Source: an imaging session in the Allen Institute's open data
# Half of layer 1's inhibitory cells fade when a film repeats

For 27 minutes in the middle of this session, a mouse watched the same 81-second film over and over. Most inhibitory neurons in its primary visual cortex carried on much as before. One group, about half of the cells imaged in layer 1, lost roughly two thirds of the signal that films had been driving in them. About half of that fall had happened by the second showing. When different footage finally appeared, the cells came back within seconds, although the mouse did not start to run.

These cells could be recognised before the repetition began, from the way they fluctuated together. Their immediate neighbours, which responded at least as much to running and more to sudden events, did not fade as a group. The top of the cortex seems to hold two intermingled inhibitory systems. One marks that something has just happened. The other stays on while the scene is unfamiliar or the animal is active. This is one session in one mouse, with one repeated film, so that description is a hypothesis and no more.

## The circuit and the experiment

Layer 1 has few cell bodies, and nearly all are inhibitory. They sit among the top branches of pyramidal neurons, where feedback from other cortical areas and input from higher-order thalamus arrive. They are therefore well placed to control how much context reaches the cells beneath. Known types include neurogliaform cells, canopy cells, cells bearing the α7 nicotinic receptor, and some that make vasoactive intestinal peptide (VIP). Lower down, layer 2/3 contains more VIP cells, which mainly inhibit other inhibitory cells, along with parvalbumin cells, which target cell bodies, and somatostatin cells, which target dendrites.

The mouse, a five-month-old female, expressed the calcium indicator jGCaMP8s in inhibitory neurons without distinction of type. Eight planes in one 400 µm wide column were imaged about 11 times a second. Counting cells seen in two planes only once, there were 452 neurons: 57 in layer 1 at a depth of 40 µm, 216 upper cells at 94–180 µm, and 179 deep cells at 238–298 µm. Every cell-type name attached to them below is a guess.

This was the passive stage of a learning study, with no task. The mouse saw 28 different films over 26 minutes, then the loop of 20 showings, then 27 more films over 24 minutes. Each of those 55 films appeared once, though whether the mouse had seen any on earlier days is unknown. The animal ran for 21% of the time, typically at only 4 cm/s, and was fully still for 45%. Responses lagged the logged film times by a constant two seconds, evidently a logging offset, and times here are corrected for it.

Sizes are given in two ways. Percentages describe a cell's fluorescence relative to its level during stillness in the five minutes before the loop. SD is the standard deviation of that cell's activity over the session.

## Layer 1 contains a sustained group and an episodic group

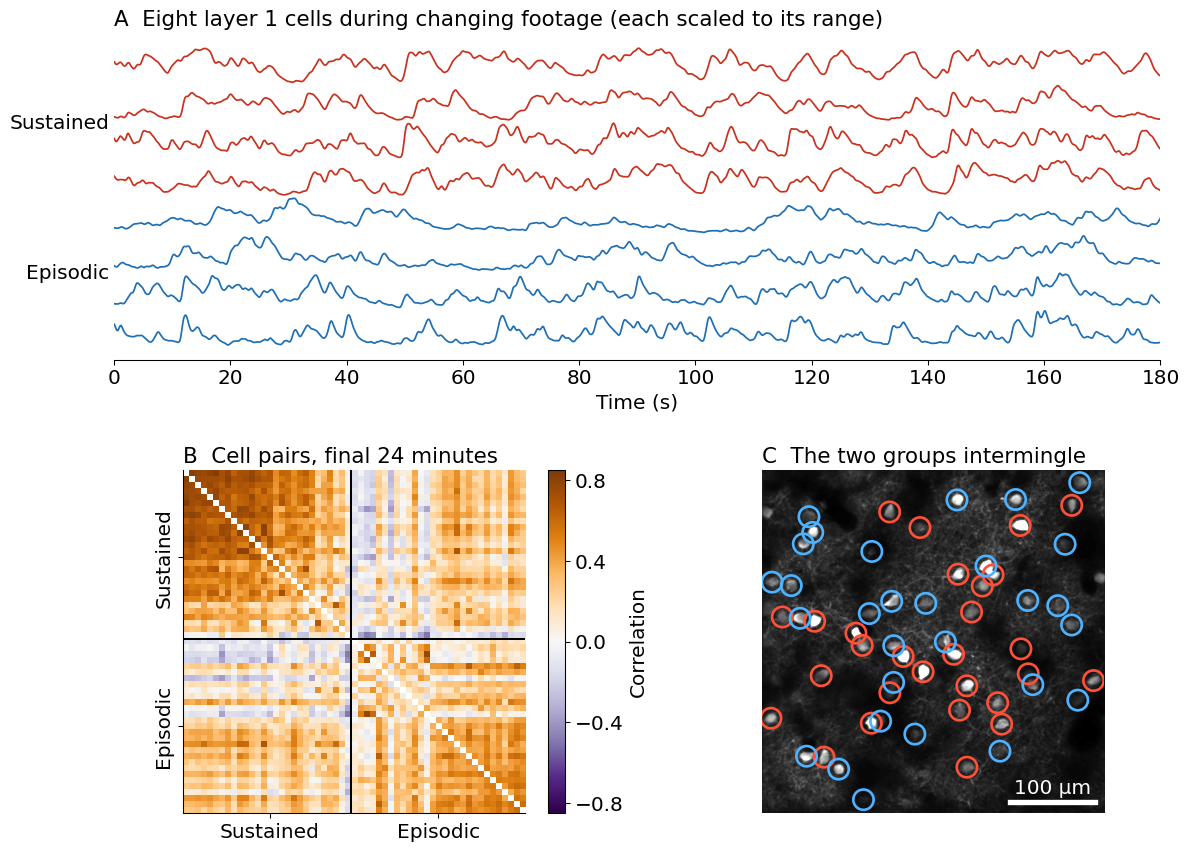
Sorted into two groups by their activity before the loop, the layer 1 cells divided into 28 "sustained" and 29 "episodic" cells. The two-way split was imposed and some cells were intermediate, but the distinction held in the final 24 minutes, on different footage. A typical sustained cell spent 52% of that time in the upper half of its range, in stretches of about 2.6 seconds separated by dips. A typical episodic cell spent 20% of the time there, in bursts of about 1.3 seconds. Both had six or seven such events a minute, so they differed mainly in how long they stayed on (panel A).

The sustained cells acted largely as a unit (panel B). The median correlation between two of them was 0.46, against 0.31 between episodic cells and 0.18 across the groups. Distance mattered little: 0.50 for pairs closer than 100 µm and 0.44 for pairs more than 200 µm apart. The groups were intermingled at chance (panel C), and both had cell bodies about 15 µm across. Discounting the glow of the surrounding fibres, the neuropil, left a correlation of 0.31 among sustained cells and none across groups. The episodic group was the more varied, and may contain several types.

Neurogliaform cells are the natural candidates for the sustained group. Other work shows that they are electrically coupled and produce slow, widespread inhibition (summarised in a 2024 preprint, PMC11247929). Coupling, or a shared input spread across the column, would explain why distant cells rise and fall together.

## The sustained cells fade within a few showings

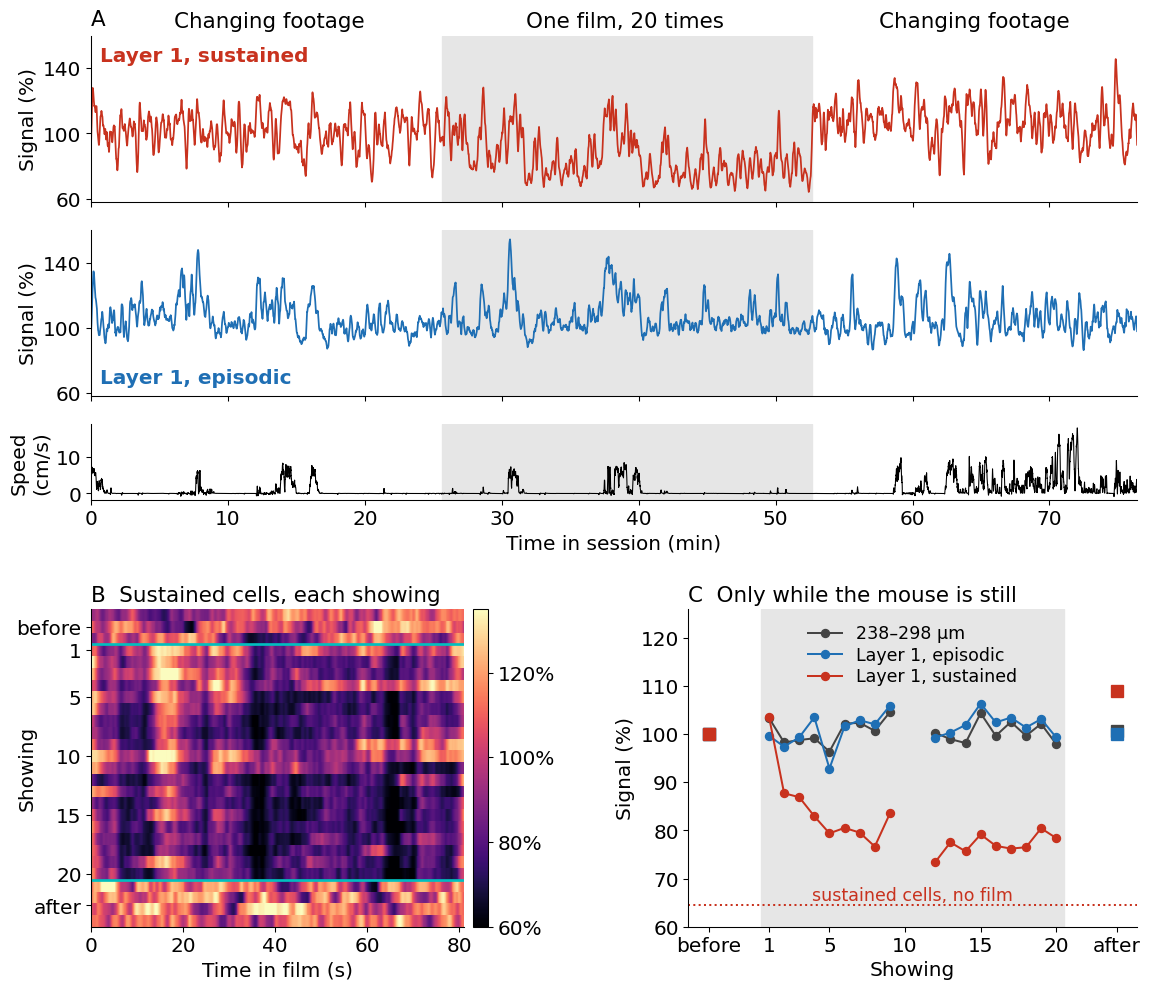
On its first showing, the looped film drove the sustained cells like any other film, to 104% of their earlier level. Comparing the same moments of the film, and only while the mouse was still, they fell to 88% on the second showing and 79% on the fifth. They averaged 77% over the last nine (panel C, where the gap marks two showings with too little stillness). In a few seconds without a film at the two ends of the session, they sat at 66% and 63%. By that rough yardstick, repetition had removed about two thirds of the difference between film and no film. Over the same nine showings the episodic cells averaged 102% and the deep cells 100%.

Individual cells also brightened or dimmed slowly, by up to threefold over the session, probably as the focus drifted. With each cell's drift allowed for, the sustained group still fell to 74%. Of its 28 cells, 21 lost more than a tenth of their signal, against 2 of the 29 episodic cells.

The looped film might simply have been a poor stimulus for these cells. Its strong first showing argues against that, though the mouse was still for only a third of that showing. So does the further decline between the second and fifth showings. The late showings also lay well outside the range of other footage: none of the 55 single films averaged less than 94%.

The faded cells still followed the film. Their peaks and troughs recurred at the same moments on a lower background (panel B). In the last five showings, these 28 cells alone still identified which of the 81 seconds was on screen 65% of the time.

Each scene returned only after 81 seconds of other scenes. If the fade is specific to what was seen, something in the brain must keep a trace for at least that long, although the mouse settling down may explain part of the first drop. Weakening of the particular synapses that each scene activates would provide such a trace. So would a fall in feedback from areas that recognise the film. There is a precedent in auditory cortex, where layer 1 cells marked by the gene Ndnf responded less in a later session to sounds that had been repeated without predicting anything (Neuron, 2018, PMC6226614). Here a similar loss developed in minutes.

## Different footage restores them at once

When the loop ended, the sustained group rose above the range of the preceding eight showings in about one second. Comparing still periods in the five minutes on either side, it went from 79% to 109%, and the median cell brightened by 32%. Of the 28 sustained cells, 23 rose by more than half an SD. Only 2 of the 29 episodic cells did. The group's step was 0.98 SD, whereas the largest rise at 42 comparison points elsewhere in the session was 0.30 SD. The cells then stayed high through six quiet minutes, so the rise was more than a startle.

Such quick recovery rules out exhaustion of the cells, and bleaching or slow drift of focus cannot produce it. Nor did it come from the neuropil, which brightened by 2% while the uncorrected cell bodies brightened by 14%. Movement hardly changed. The mouse was still for 75% of the time before the switch and 70% after.

Arousal without movement is the hardest rival, because no pupil measurement was available. The 40 most running-sensitive cells below layer 1 offer a substitute. They rose by 1.76 SD with running but only 0.24 SD at the switch. Allowing for their activity reduced the sustained cells' step only from 0.98 to 0.91 SD. However, those 40 cells also declined during the loop, by 0.72 SD, so the mouse probably did grow less alert. Allowing for that reduced the fade from 0.95 SD to between 0.5 and 0.8, depending on how tightly the two sets of cells are taken to be linked. The return is better separated from arousal than the fade is.

## Sensitivity to repetition thins out with depth

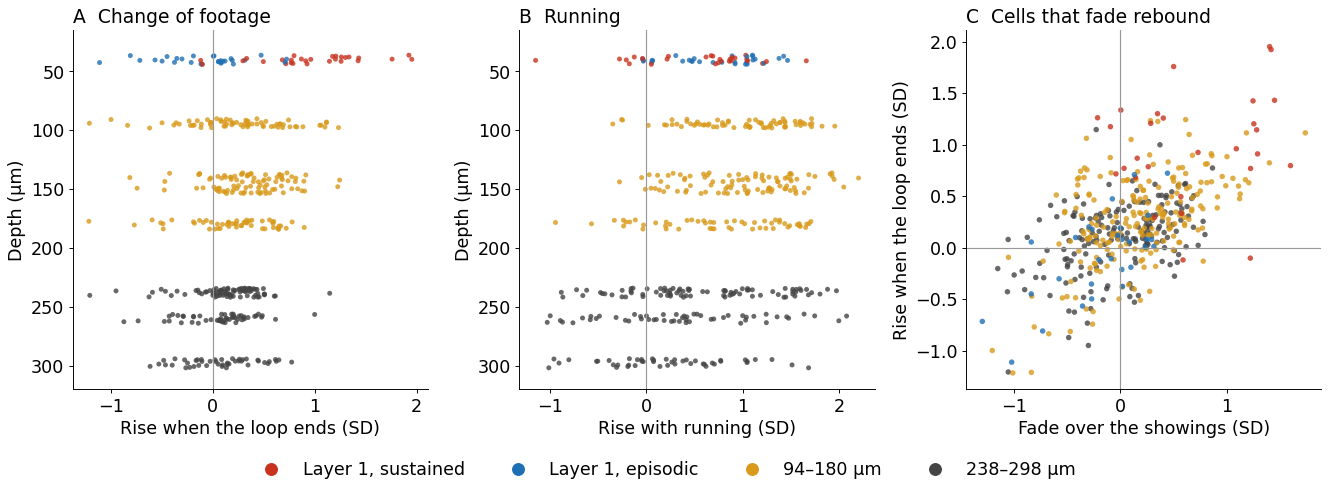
The end of the loop raised activity by more than half an SD in 44% of layer 1 cells, 31% of upper cells and 8% of deep cells (panel A). At comparison points, about 2% of cells did so. Poorer imaging at depth was not the reason: among cells with clean signals the fractions were 53%, 42% and 7%. Allowing for arousal left layer 1 at 44%, but cut the upper cells to 18% and removed their average fade altogether. Layer 1 therefore carries the clearest effect of repetition. In upper layer 2/3, repetition and state cannot be told apart, because over half of the cells standing in for arousal lie there themselves.

Across the column, cells that had faded most tended to rebound most, with the two changes measured on separate showings (panel C). The correlation was 0.57, or about 0.25 if slow changes in baseline brightness are left in. A cell's response to running was a poor guide to its rebound, with a correlation of 0.20.

A few cells did the reverse. Twenty-three dropped by more than half an SD when the loop ended, barely more than the 19 expected by chance. Yet 21 of them had been climbing over earlier showings, compared with 38% of other cells. This hints at a small population that prefers the familiar film.

Other experiments suggest identities for both. VIP cells in layer 2/3 are driven by novel images and suppressed by familiar ones (eLife, 2020, PMC7043888). Somatostatin cells in layer 4 become more active as a grating grows familiar over days (Journal of Neuroscience, 2021, PMC8287992). Somatostatin cells also inhibit layer 1 Ndnf cells, according to the auditory study above, so their recruitment could contribute to the fade. The grating study also found parvalbumin cells disengaging from familiar stimuli. The deep cells here, which should include many parvalbumin cells, showed no average decline within half an hour.

## Sudden events mainly reach the other half of layer 1

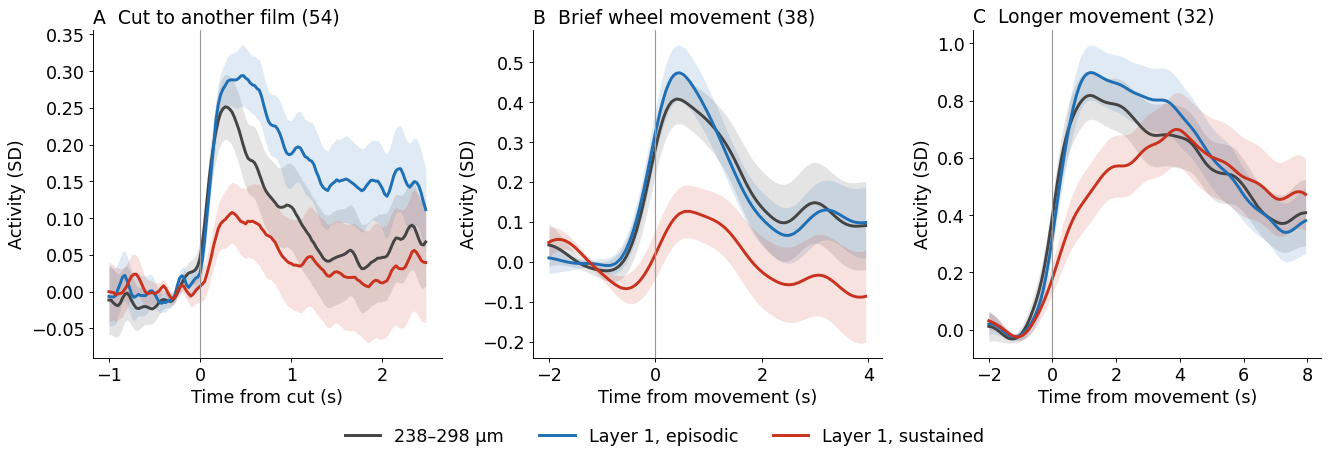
The cells that distinguished repeated from changing footage were not the ones that best marked a change of scene. The 54 cuts into a new film excited 194 of the 452 cells and suppressed only 3. This was a column-wide signal, shared with the neuropil, and only about 30 cells responded more than their surroundings predicted. Deep cells peaked about 0.3 seconds after the cut, and about half of them responded. In layer 1, 20 of the 29 episodic cells responded, but only 4 of the 28 sustained cells (panel A; shading is the standard error across events).

The mouse's own movements divided the groups in the same way. Brief movements of the wheel raised episodic cells by 0.47 SD and sustained cells by 0.13 SD (panel B), a gap that narrows to twofold if the smallest twitches are left out. When movement went on longer, episodic cells were near their peak within about a second. Sustained cells needed about 4 seconds, and reached about three quarters of that height (panel C).

Sustained cells thus behave as though they accumulate input over seconds. That would fit the slow approach to firing known in neurogliaform cells, although slower calcium handling could look the same.

## Running adds activity and partly masks the fade

Running excited 73% of the cells and suppressed 6–8%, judged against time-shifted records of the wheel. The median rise was 1.04 SD in upper cells and 0.38 SD in deep cells, and about four fifths of the suppressed cells were deep (depth figure, panel B). The two layer 1 groups responded similarly, at 0.73 SD for sustained cells and 0.89 SD for episodic cells. The neuropil rose too. Discounting everything shared with it, a severe test, halved the median rise and removed it in deep cells.

Running mostly lifted activity without enlarging the response to the film. At matched moments of the loop, the median cell sat 1.1 SD higher. Its film-driven swings were 0.88 times the size of its average resting response, much like the 0.92 of individual resting showings. This rests on under three minutes of running, nearly all between the fourth and eleventh showings, and saturation of the indicator could hide some amplification.

That running brought the faded sustained cells back to 102%, still short of the 112–113% they reached when the mouse ran during changing footage. These cells are therefore not pure detectors of novelty, since either unfamiliar input or an active animal can hold them up. Acetylcholine is a plausible source of the second drive. Inhibitory types with more axon in layer 1 are known to fire more during arousal, while types that prefer rest express more inhibitory acetylcholine receptors (Nature, 2022, PMC9279161).

## The column keeps a dense, accurate record of the film

All 452 cells followed the looped film more consistently than time-shifted versions of their own activity. The median correlation between two single showings was 0.43, where chance stayed below about 0.05. Deep cells were more reliable than upper cells, at 0.54 against 0.38. Running locked to the film was not the cause, since reliability rose to 0.56 in four almost motionless showings. Discounting the neuropil left it unchanged.

Cells responded at many moments of the film. On a scale from 0 for uniform activity to 1 for a response at a single moment, the median calcium signal scored 0.20. Firing is probably more selective, since the events inferred from those slow signals scored about 0.5. The cells also shared much of their response. Two patterns of activity accounted for half of the repeatable variation, and nine for 80%.

Even so, the population identified the current second of a held-out showing 98% of the time, against a chance level of 1.2%. Twenty-five random cells managed 70%. Accuracy was 98% in both the first and last five showings, and 96% during running. Broad but distinct responses are what one would expect if each inhibitory cell pools a somewhat different set of excitatory neurons. Repetition changed how active certain cells were, while the column's record of the film stayed intact.

## Without the film, most inhibitory cells are quieter

The session held only about seven seconds without a film at each end, with unknown screen content and some movement, so this evidence is thin. Three quarters of the cells were less active in both gaps than in the adjoining minute of film, including 25 of the 28 sustained cells. Only 27 cells were more active in both. The cells that fell furthest were those most involved in the film's dominant pattern of activity (correlation 0.66). That pattern probably reflects the overall strength of visual drive.

The column also fluctuated on its own while the mouse sat still in the loop. Beyond the average response to the film, one shared fluctuation carried 21% of the remaining variance and moved 99% of cells in the same direction. The neuropil followed it closely (correlation 0.8), and it rose with even the tiniest twitches of the wheel (about 0.3). It may therefore partly reflect arousal or fidgeting. Changes in local excitation and eye movements could also contribute.

## What this may mean

The session shows that an identifiable half of the layer 1 cells in this column is strongly active during changing footage, subsides when a resting mouse sees a film repeated, and recovers within seconds. If these are neurogliaform cells, their fading should relieve the top branches of pyramidal neurons of a slow, steady inhibition. Feedback would then have more influence when a scene is familiar, and direct visual input relatively more when it is new or the animal is moving. That is a guess, since no pyramidal cells were recorded. Molecular identification of the two groups would test the first step. Interleaving repeated and new films while measuring the pupil would show whether the fade is a memory of particular scenes or a more general response to monotony.

